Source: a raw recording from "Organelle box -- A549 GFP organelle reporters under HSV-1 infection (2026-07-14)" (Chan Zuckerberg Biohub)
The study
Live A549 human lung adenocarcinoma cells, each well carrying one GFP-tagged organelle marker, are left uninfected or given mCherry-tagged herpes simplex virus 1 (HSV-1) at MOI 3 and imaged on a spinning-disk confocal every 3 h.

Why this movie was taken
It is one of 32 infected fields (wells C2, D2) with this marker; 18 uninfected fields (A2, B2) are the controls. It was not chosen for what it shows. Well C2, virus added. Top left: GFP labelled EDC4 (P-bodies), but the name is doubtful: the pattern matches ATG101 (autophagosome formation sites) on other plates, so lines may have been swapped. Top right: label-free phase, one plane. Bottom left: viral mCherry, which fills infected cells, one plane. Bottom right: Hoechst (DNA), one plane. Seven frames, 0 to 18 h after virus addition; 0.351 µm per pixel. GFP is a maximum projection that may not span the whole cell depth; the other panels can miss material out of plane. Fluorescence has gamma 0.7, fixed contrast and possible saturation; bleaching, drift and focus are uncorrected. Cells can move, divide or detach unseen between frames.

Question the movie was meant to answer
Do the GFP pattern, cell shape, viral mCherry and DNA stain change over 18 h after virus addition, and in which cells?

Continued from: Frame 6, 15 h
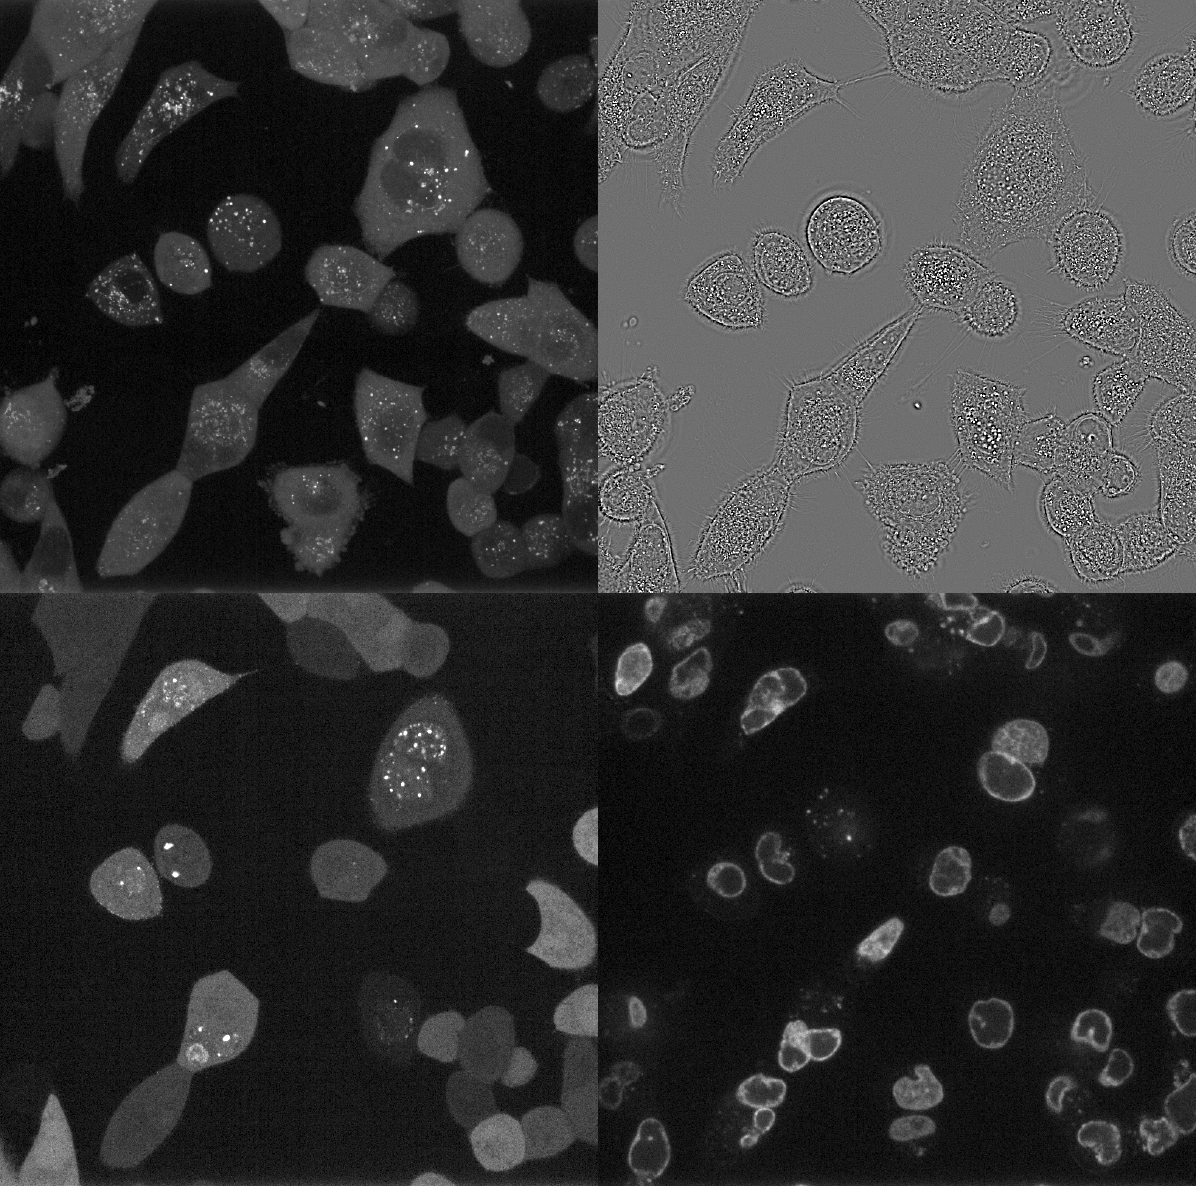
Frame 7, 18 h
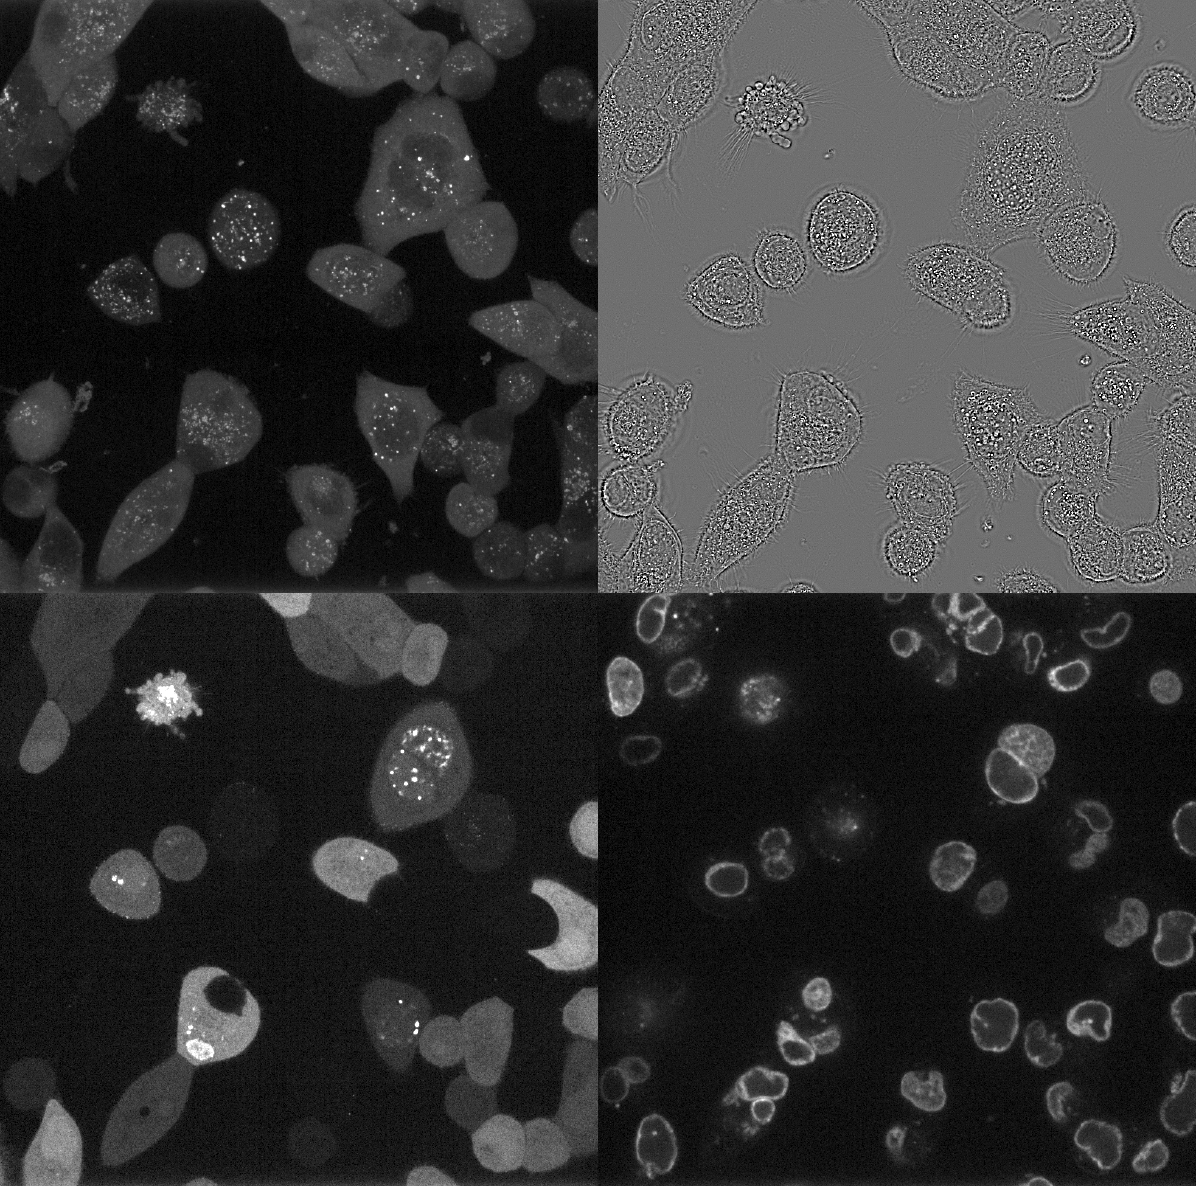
One infected cell now shows what looks like cell death. The mottled-nucleus cell has collapsed into a small blebbing body on retraction fibres, its chromatin broken into specks. It retains mCherry, so its membrane has not grossly ruptured; apoptosis fits, and packing into less volume may explain part of its brightening. Uninfected fields also contain a few blebbing cells with condensed nuclei, so this single death cannot be pinned on the virus.

Late cells are still turning positive, and few remain without mCherry. The former teardrop cell is now faintly positive, as is the round cell below the binucleate one. The hollow-nucleus cell, dim at 15 h, is now clear, supporting replication compartments preceding obvious reporter.

The negative spindle cell has retracted onto the upper lower-left chain cell. Its nucleus, now compact, occupies most of a sharp mCherry-poor hole; the hole is somewhat larger than the nucleus, so it probably holds the rounded cell body. Overlap or engulfment fits; the boundary argues against fusion there. The bright right-edge cell is still notched by a neighbour, so simple overlap or indentation may be the commoner explanation.

The paired large nuclear mCherry foci seen at 15 h are gone or out of plane, so stable aggregates are less certain. GFP puncta persist even in the collapsing cell, so over 18 h chromatin follows infection far better than puncta do.

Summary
HSV-1 turns these A549 cells into factories for viral DNA and protein, and each cell passes through that program on its own schedule. At 0 h the cells were spread and made no detectable mCherry. Some blebbed or rounded by 3 h, with partial recovery by 6 h. At 6 h two edge cells held the first faint reporter. At 9 h about a dozen cells had mCherry, and many of their nuclei had become hollow with a chromatin rim, as expected when viral replication compartments push host DNA outward (PMC6832731). From other work, viral genes are expressed in waves, and later ones depend on viral DNA replication. Reporter brightened and reached about three-quarters of cells by 15 h, as the layer broke into rounded or spindle cells; bright mCherry foci lay inside nuclei. At 18 h late cells were still becoming positive, and one strongly positive cell had collapsed into a blebbing body with speckled DNA, which fits apoptosis. Delayed first-round infection and secondary spread cannot be separated here.

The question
The movie, set beside uninfected fields, answers largely yes for three of the four signals. Viral mCherry is first traceable at 6 h and clearly rises from 9 h, at different times in different cells; uninfected fields show none. Chromatin changes too: rimmed, hollow nuclei occur mainly in mCherry-positive cells, while most negative nuclei stay even and hollowing is almost absent without virus. Cells lose contacts and spread area: cell cover fell from about 73% at 3 h to 38% at 18 h, with similar losses in another field of this well, whereas three uninfected fields filled in to 82–92%. Shape loss therefore goes with virus exposure, although negative cells show it before reporter. Blebbing alone is not specific, since it also occurs without virus. GFP puncta per cell area were similar in positive and negative cells and within the range of uninfected fields; no consistent infection effect appears. Few wells, the 0 h focus difference, changing cell shape and doubtful marker identity limit that conclusion.

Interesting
1. Two nuclei in one apparent cell behave differently. Two neighbouring cells share an outline by 6 h, with a border still visible; by 9 h the border is gone. From 9 to 18 h one nucleus is hollow and the other even, yet both contain mCherry foci within one mCherry-filled cytoplasm. This favours early fusion over simple overlap and suggests that chromatin displacement, and perhaps replication, is controlled nucleus by nucleus. Confidence: moderate. Test with a membrane label, z-stacks and viral-DNA FISH.

2. Chromatin can reorganise before reporter is obvious. One lower-right cell had an even nucleus at 9 h, then a hollow one with dim mCherry at 15 h, and clear mCherry at 18 h. Reporter maturation or late expression could explain the lag. Confidence: fairly high for the order in this cell, low for its generality. Test with ICP8 staining and faster imaging.

3. A negative spindle cell ended inside the outline of a positive cell at 18 h, its nucleus occupying most of an mCherry-poor hole. Engulfment or overlap could explain this. Confidence: low between them. Test with z-stacks and membrane and lysosome markers.

